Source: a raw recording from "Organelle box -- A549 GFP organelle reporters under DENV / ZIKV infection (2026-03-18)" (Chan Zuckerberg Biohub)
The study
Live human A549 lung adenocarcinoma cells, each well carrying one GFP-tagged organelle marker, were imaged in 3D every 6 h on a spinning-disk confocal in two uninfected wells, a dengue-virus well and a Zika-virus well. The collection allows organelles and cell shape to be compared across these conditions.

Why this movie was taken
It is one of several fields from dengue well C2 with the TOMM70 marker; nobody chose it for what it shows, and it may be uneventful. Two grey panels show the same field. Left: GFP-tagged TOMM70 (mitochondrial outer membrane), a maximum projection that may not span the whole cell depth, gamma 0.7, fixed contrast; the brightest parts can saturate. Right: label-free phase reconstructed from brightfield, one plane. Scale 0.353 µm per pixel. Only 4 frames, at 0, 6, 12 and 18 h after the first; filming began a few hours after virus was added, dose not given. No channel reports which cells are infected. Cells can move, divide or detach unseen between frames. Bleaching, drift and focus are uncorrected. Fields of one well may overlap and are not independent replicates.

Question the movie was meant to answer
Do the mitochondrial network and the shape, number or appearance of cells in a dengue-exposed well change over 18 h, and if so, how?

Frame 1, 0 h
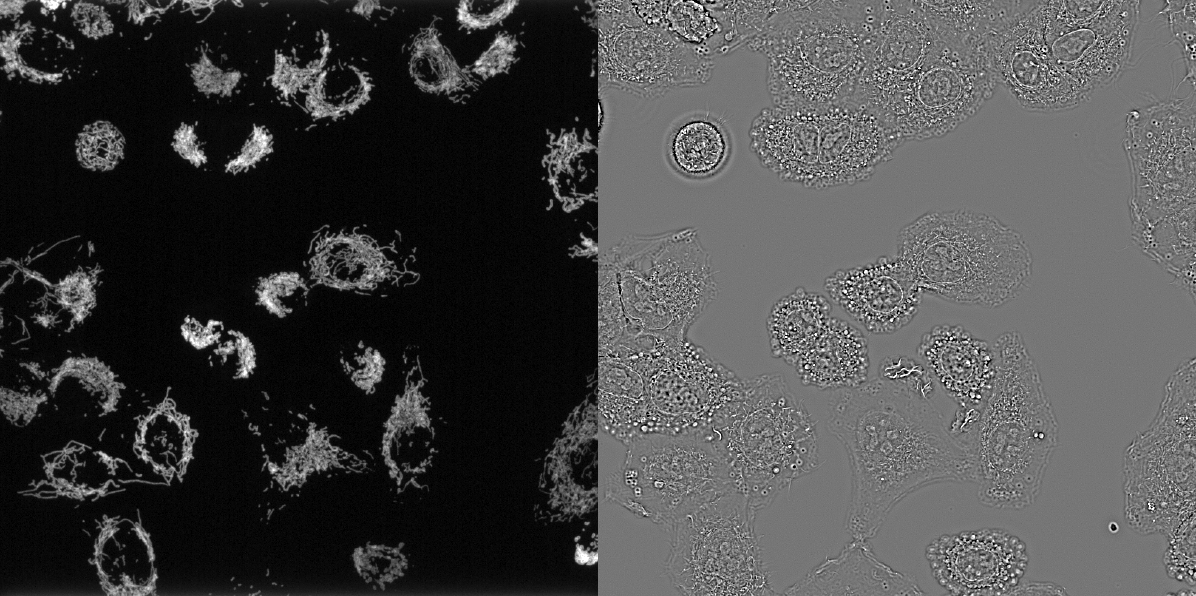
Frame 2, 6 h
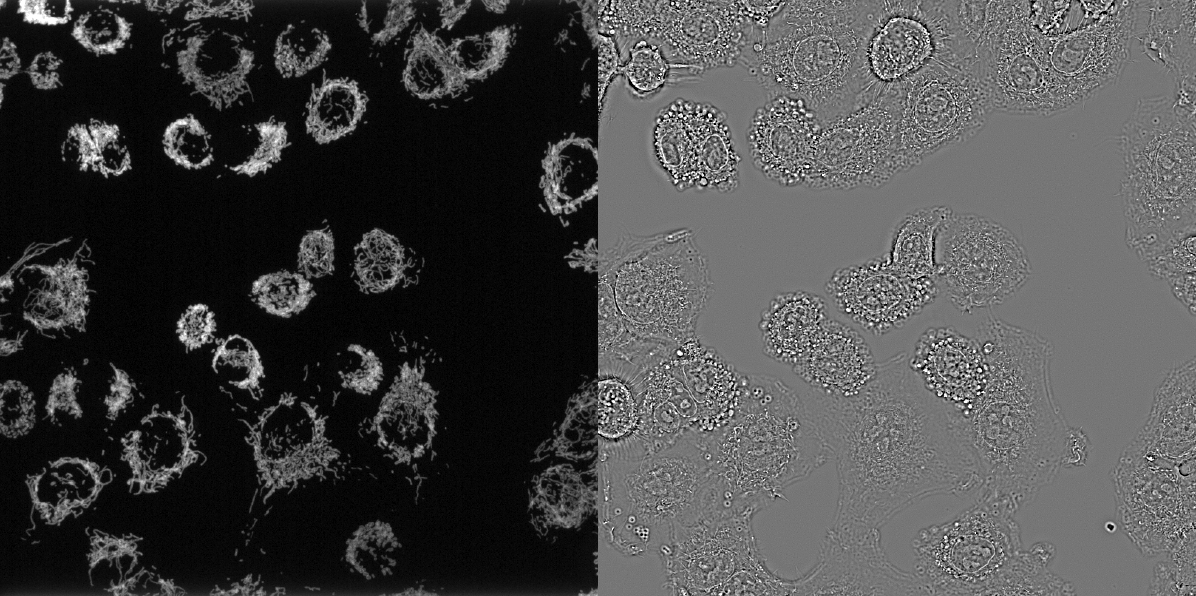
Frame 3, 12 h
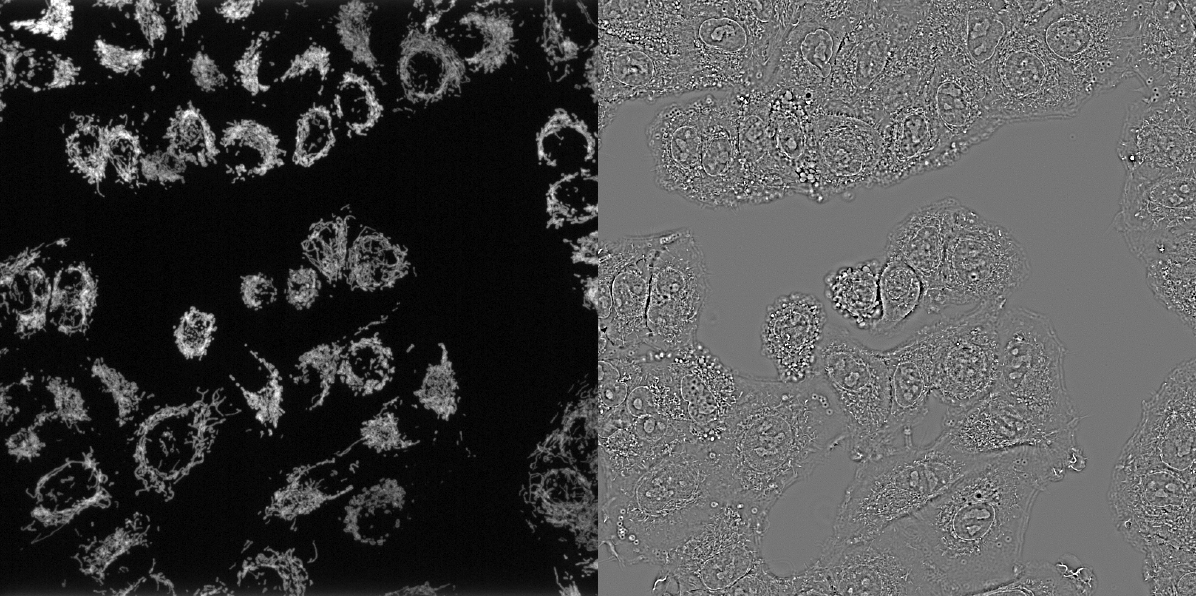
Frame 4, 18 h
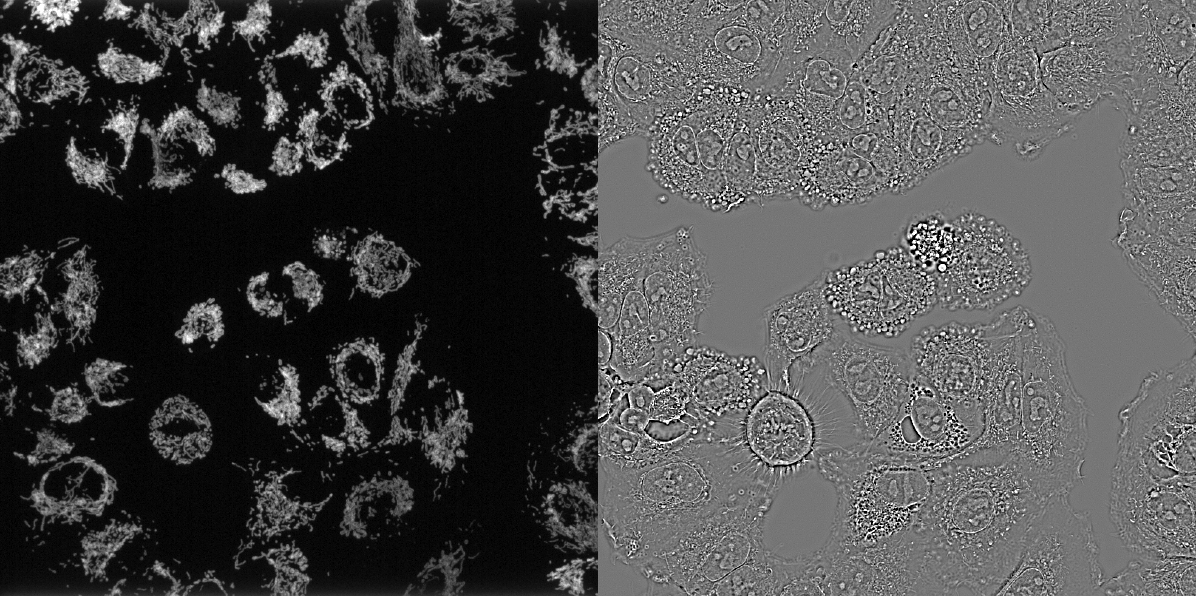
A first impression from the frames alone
Two neighbouring cells fill with perinuclear vacuoles within 6 h while their mitochondria stay threadlike. At 18 h two cells show a honeycomb of small clear pits around the nucleus in phase. One also has a clear compartment about 10 µm long against its nucleus. TOMM70 threads run between the vacuoles without collapsing. Swollen ER, endosomes or macropinosomes are all possible. Flaviviruses remodel ER, so a virus effect is plausible but unproven. The notes found no such cells in three uninfected fields and one similar cell elsewhere in this well. Two vacuolated cells in one cluster could mean siblings, local spread of infection or a shared local stress.

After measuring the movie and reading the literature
Five dengue-well cells contain clear bubbles at 18 h
At 18 hours, five of about 99 cells in three fields of one dengue-exposed well were packed with clear bubbles around the nucleus while their mitochondria looked normal; none of about 67 cells in two uninfected fields were, but these numbers are too small to blame the virus.

The boldest claim the images allow is a small count. At 18 h, 5 of about 99 cells in three fields of one dengue-exposed well are packed with clear pits around the nucleus. None of about 67 cells in two uninfected fields and none of about 45 in one Zika field are. Against uninfected fields this gives p=0.07, and p=0.25 without the field in which the finding was chosen. A virus effect is not established. Infection, the swollen organelle and later fate cannot be tested here.

The vacuoles themselves are convincing. The pits are closed, dark, bright-walled and about 1.3-1.5 µm across, stop at the cell border and lie beside sharp, normal neighbours. One cell has a compartment about 8 by 4 µm against its nucleus. The phase image is one plane without a stack, so a focus effect is unlikely but not excluded. Appearance within 6 h is supported by site in 3 of 5 cells; the other two have no secure precursor. None was seen in earlier dengue frames (p=0.002).

The first reader counted two neighbours; a third cell lies at the field edge and one in each of two other fields, so a purely local cause is not needed. Automatic measures help only partly. Strict pit counts are higher in dengue fields at 18 h (38, 32, 24 against 9 and 8), but DENV_7 had 23 at 6 h, Zika 22 at 6 h and an uninfected field 20 at 0 h. A dark-fraction score places the five cells at only the 86th-99th percentile, among granular and rounded cells of all conditions. Recognition rests on texture seen by eye, not blind.

In the four cells measured, mean mitochondrial branch length is 1.7-2.2 µm against field medians of 1.7-1.8, so no fragmentation is visible. TOMM70 is lower in pits than in walls but not absent, as expected of a maximum projection, which can lay threads over vacuoles. Threads 'between' vacuoles is therefore partly shown.

The nearest opened paper is a review of ER-derived vacuolation and paraptosis-like death in Zika infection. Dengue vacuolates monocytes, and vacuolated cells occur in dengue-infected glioma cells. Dengue also impairs mitochondrial fusion in A549. Drug-induced macropinosome vacuoles in A549 could look similar (abstract). What is left as new is narrow: a live view in a dengue-exposed A549 well with normal-looking mitochondria. No paper on these data was found. The decisive check is blind scoring of all 8 dengue, 9 Zika and 16 uninfected fields, then dengue-antigen and ER staining.

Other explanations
1. Well-level stress or handling, not virus. For: a single dengue well, so virus and well cannot be separated. Against: absent from the fields opened in two uninfected wells. About 25%.
2. Rare spontaneous vacuolation missed in controls. For: 0/67 allows up to 4.4%, close to the 5/99 seen. Against: 0 in earlier frames of every field. About 25%.
3. Organelle: macropinosome or late-endosome swelling instead of ER. For: round, phase-lucent, one very large compartment; drug-induced methuosis in A549 (PMC9267113, abstract only). Nothing here excludes it. About 40% as origin, compatible with any trigger.
4. Focus, surface dimples or phase-reconstruction artefact. For: one plane, no stack to check. Against: sharp nuclei and neighbours, pits end at cell borders, polygonal packing in DENV_4. About 5%.
5. Lipid droplets: the bright granules are the likely droplets and these pits are dark. About 2%.
6. Swollen mitochondria: TOMM70 does not ring the pits. About 2%.
7. Siblings or local spread: untested; weakened by cells at the field edge and in two other fields.

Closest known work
Nearest opened: PMC6971992 (passages opened), a review describing, from Monel et al. 2017 EMBO J (not opened), ER-derived vacuoles and paraptosis-like death in Zika-infected cells. Same: vacuolation in a flavivirus-exposed culture. Differs: Zika, with infection, ER origin and fate established.
PMC8121593 (passages opened): dengue exposure vacuolates blood monocytes at 24 h (82.5% vs 24.1%). Differs: phagocytes, fixed stain.
PMC10476378 (passages opened): vacuolated cells and hypertrophic ER by electron microscopy in DENV3-infected U251 glioma cells. Differs: cell type, fixed.
PMC4696832 (passages opened): dengue impairs mitochondrial fusion in A549; shorter mitochondria would be expected in infected cells. Differs: no vacuoles in the passages read.
PMC9640912 (passages opened): live ER expansion during dengue; no vacuole passage returned.
PMC9431523 (passages opened): Zika effects on A549 by impedance; no vacuole description returned.
PMC9267113 (abstract only): methuosis in A549 caused by a drug.
What is left as new: only the live, label-free sight of such cells in a dengue-exposed A549 well together with a normal-looking TOMM70 network in 4 cells.

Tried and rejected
Loose pit detector: flags granular and rounded cells everywhere. Strict detector: partly supportive, misses 3 of 5 cells as clusters. Dark-fraction score over 694 cell views: does not separate honeycomb cells from granular ones. Shuffled 18 h tiles: those I picked (3, 6, 11, 15, 20) were all dengue, but I had already seen the frames, so this is not a blind test. Clear areas in ZIKV_4 and at the main field's left edge were not counted because they may be clefts between cells; counting them would add one Zika case and weaken the contrast. Siblings or local spread: not supported, not tested. Phase display shift: mean 118.0-118.1 in all frames.

